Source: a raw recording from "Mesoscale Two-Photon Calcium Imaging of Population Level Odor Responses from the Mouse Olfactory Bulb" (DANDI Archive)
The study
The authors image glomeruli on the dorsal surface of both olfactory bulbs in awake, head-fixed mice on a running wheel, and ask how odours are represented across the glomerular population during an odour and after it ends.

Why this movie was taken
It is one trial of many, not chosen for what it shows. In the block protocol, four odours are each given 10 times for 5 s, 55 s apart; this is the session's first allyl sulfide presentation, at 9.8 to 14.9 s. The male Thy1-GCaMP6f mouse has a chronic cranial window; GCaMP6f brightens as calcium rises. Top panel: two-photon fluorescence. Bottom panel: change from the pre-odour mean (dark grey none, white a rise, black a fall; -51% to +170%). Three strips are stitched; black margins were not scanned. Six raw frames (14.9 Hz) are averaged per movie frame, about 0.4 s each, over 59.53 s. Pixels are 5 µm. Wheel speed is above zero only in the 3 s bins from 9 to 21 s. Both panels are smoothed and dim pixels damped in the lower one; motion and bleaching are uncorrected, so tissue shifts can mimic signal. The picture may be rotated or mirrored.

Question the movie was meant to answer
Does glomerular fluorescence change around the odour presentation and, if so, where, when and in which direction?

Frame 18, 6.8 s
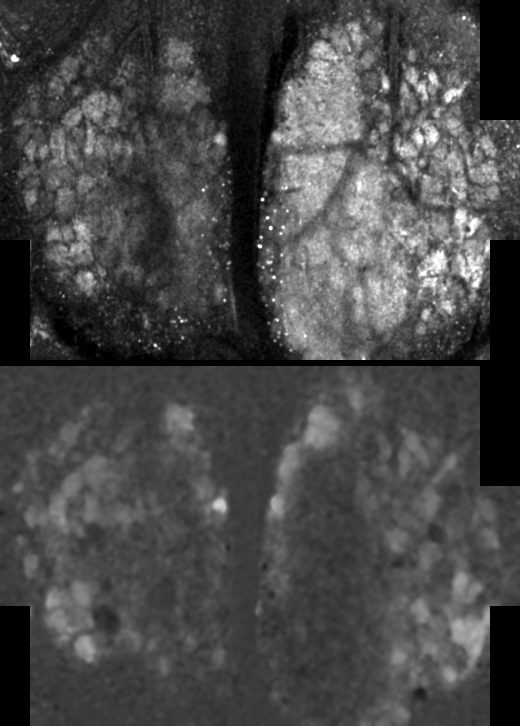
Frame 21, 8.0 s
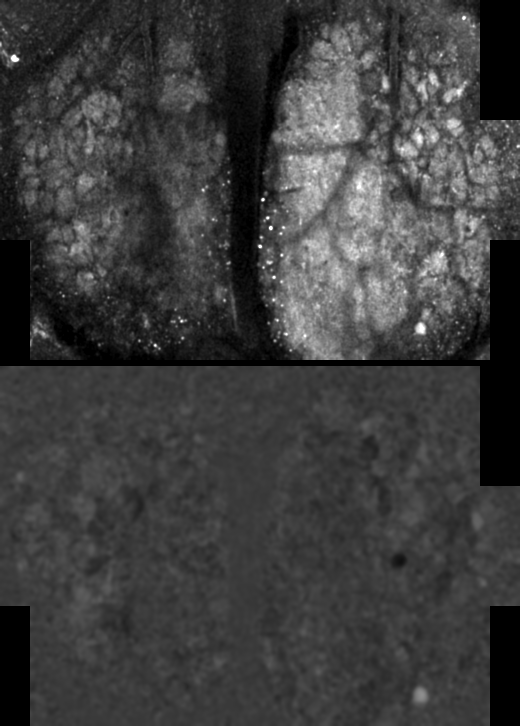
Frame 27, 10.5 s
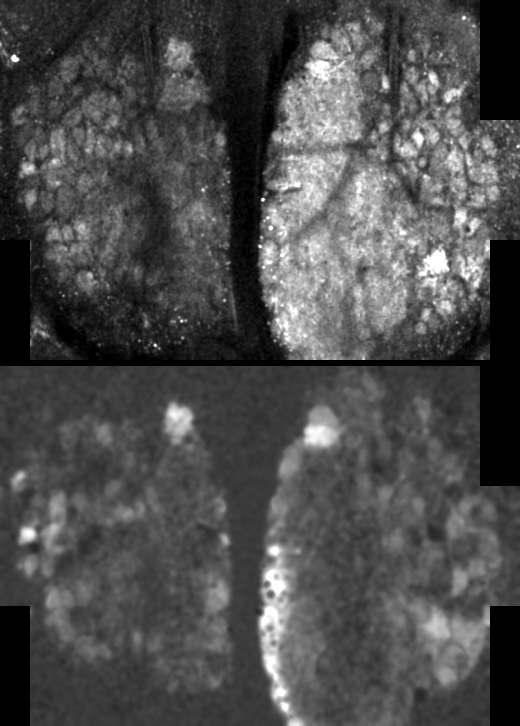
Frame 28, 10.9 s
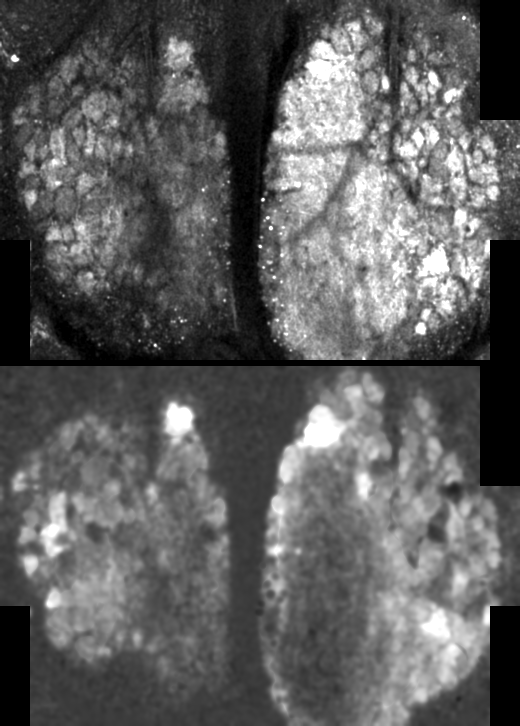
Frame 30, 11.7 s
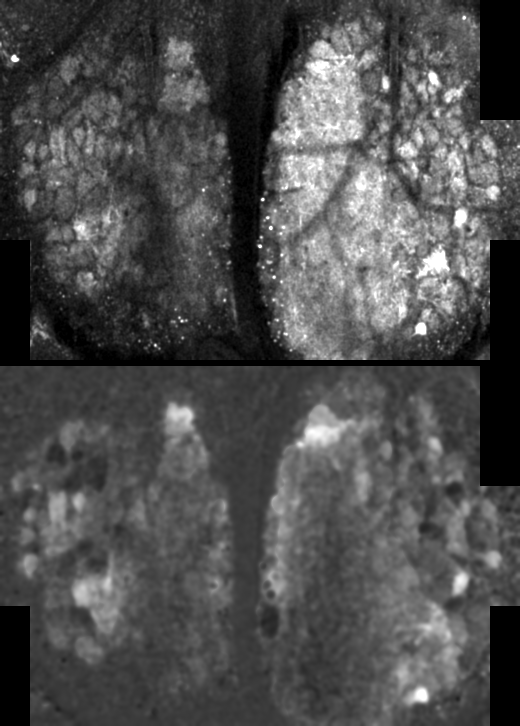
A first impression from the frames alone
A glomerulus changes sign: below baseline in broad bursts, excited late in the odour. Seen: what looks like one patch is dark among brightening neighbours in the 6.8 s burst, at odour onset (10.5-11.7 s) and in the rises near 28.6 and 55.9 s. It is also dark at 40.6, 50.7 and 53.5 s. It turns strongly bright at 12.9-14.1 s and again at 16.1 s, mostly when the shared signal is low, and it falls during the 15.3 s surge. The notes describe its late rise and list odour-raised glomeruli as silent in bursts; they do not link this one to repeated suppression. Inference: output neurons here may be inhibited by population activity and driven specifically by allyl sulfide, so the odour excites them only when surround inhibition relaxes. Slow sensory recruitment is an alternative. A broad focus shift does not readily explain both signs in one glomerulus.

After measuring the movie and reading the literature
Bulb glomerulus skips shared bursts, responds late
One small odour-processing unit in a mouse's olfactory bulb, and a roughly mirror-placed patch in the other bulb, stayed almost flat while nearly everything around them lit up at the start of a garlic-like odour, then switched on abruptly about 3 seconds later, in the single trial available; whether it is also pushed below rest during shared bursts differs between recordings.

The main limits come first: the late excitation rests on one allyl sulfide trial, no breathing record exists, and this movie does not show the repeated suppression that the first reader described.

In this trial nearly all the imaged glomerular layer brightens together in a spontaneous burst at 6.8 s and at odour onset. One compact glomerulus in the brighter bulb does not join. The patch that looks dark in bursts and the patch that is bright at 12.9-13.3 s are one place: the centres agree within 2 px and the dark areas cover 88-97% of the bright one. Its rise is abrupt, from 26% to 91 and 105%, as its surround drops to 28-29%, five frames after the population's step. Registration shifts and surround structure argue against motion or focus. Averaging over 0.4 s and smoothing may hide small falls but cannot make this delayed step.

Dark among bright neighbours here mostly means flat. At onset it averaged +2.4%; over nine other shared rises it fell in 5, changed by +0.5% on average, and exceeded the population in 3. Its coupling outside the odour is -0.07 against a tissue median of 0.61.

The other sessions disagree. In rec_16120030, five vessel registrations point to a patch that fell in 8 of 8 shared rises, by 9.3% on average (p 0.008). In rec_16120028 the aligned site followed the population (r 0.57). Thus uncoupling repeats in 1 of 2, and true suppression is supported in that one session if the glomerulus is the same.

A left patch shows the same step at 12.9 s. With this glomerulus it forms one of only two clusters among 573 tiles gaining at least 30% after onset, though a looser limit adds others. It is roughly, not exactly, mirror-placed, and the two do not match in quiet periods (r 0.14). A shared receptor is therefore an inference.

The best reading is weak drive from the shared signal and late recruitment by allyl sulfide. Inhibition by the population is a serious rival, raised by rec_16120030 but weakened by the present movie and by the fact that equal surround levels went with 26% at 12.5 s and 103% at 14.5 s. Slow or facilitating input is published in PMC8059884, the nearest paper opened; PMC11908152 describes suppressed-to-excited glomeruli across concentration. The source raises release of inhibition for OFF responses, and the passages read do not report this within-odour case. What remains new is a single well-resolved example. The other nine allyl sulfide trials, with sniffing recorded or inferred, would test whether the delay repeats and whether bursts push this glomerulus down.

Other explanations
1. Active inhibition by population activity, relaxed late in the odour (first reader), about 35%. For: 8 of 8 falls in rec_16120030 (p 0.008), dips in the four largest bursts here, short-window alternation. Against: 5 of 9 falls and mean +0.5% here; coupled in rec_16120028; not negative at odour onset; surround level alone does not set it, since at 14.5 s it was 103% with the ring at 52%, but at 12.5 s 26% with the ring at 53%. Testing needs an inhibition block or input imaging.
2. Suppressed sensory glutamate input, about 5%. PMC8059884 found suppressive calcium responses nearly always had suppressed glutamate. This indicator cannot separate it from rival 1.
3. Motion, focus, adjacent patches or processing, about 3%. Against: overlap 88-97%, surround fine structure 0.91-0.92 at the rise (0.96 baseline), same step in the left bulb. For: the trace correlates 0.48 with sideways shift over the clip, as both rise after odour onset; 16.1 s is affected.
4. Running or trial-1 arousal, about 2%. Wheel speed is above zero at 9-21 s. A general effect should reach other tiles, but no trial without running exists here to exclude a specific one.

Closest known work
Nearest: PMC8059884 (opened, passages): glutamate and calcium imaging of mitral/tufted dendrites, with facilitating, adapting, suppressive and biphasic responses over inhalations. Same: diverse within-odour time courses. Left as new: one glomerulus uncoupled from shared bursts that then steps up late, with a similar left patch, in one trial.
PMC11908152 (opened, passages): awake mitral/tufted glomeruli going from suppressed to excited with concentration, modelled with interglomerular normalisation. Same: both signs with inhibition. Differs: across concentration, not time.
PMC3610170 (opened, passages): awake mitral/tufted activity with global sniff-related fluctuation; says each sniff gives a small response in all glomeruli. Differs: this glomerulus looks like an exception.
PMC13116878 (opened, passages): glomerulus-specific basal activity; discussion cites airflow responses in about 50% of glomeruli for sensory axons, 80% for mitral dendrites. Differs: no odour delay.
PMC13066794 (opened, passages): source; OFF activity inverted from ON. Differs: this rise is inside the odour.
PMC6367436 (search listing only): lateral inhibition from a handful of glomeruli.

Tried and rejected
Different adjacent patches: rejected by overlap. Motion or focus as cause of the rise: rejected. Consistent suppression in this movie: not supported. Saturation: at most 6.5% of pixels in the local window, at 10.9 s, in bright neighbours. Exact mirror placement: reflection fit failed; with assumed midlines 255-262 the patch is 7-21 px from the mirror point, a radius holding 0.6-5.9% of left tissue. Quiet-period pairing: fails. Left partner in other sessions: best matches 0.39 and 0.41 not convincingly placed. First-draft statements corrected: only two rises exceed the population (three do), and this pair alone is slow by half-maximum (only the right patch is in the tile map). Processing: six-frame averaging (0.4 s) and about 11 µm smoothing could blur sniff-scale signals and mix in neighbours, so a small fall may be hidden; neither can create a step about 2 s after the population or a near-100% rise over a dimmer ring. Both patches lie inside the middle strip, away from its seams. The 60 s excerpt limits the record to one odour trial. Positive control: the correlation measure finds strong coupling in ordinary tissue, median 0.61-0.77.

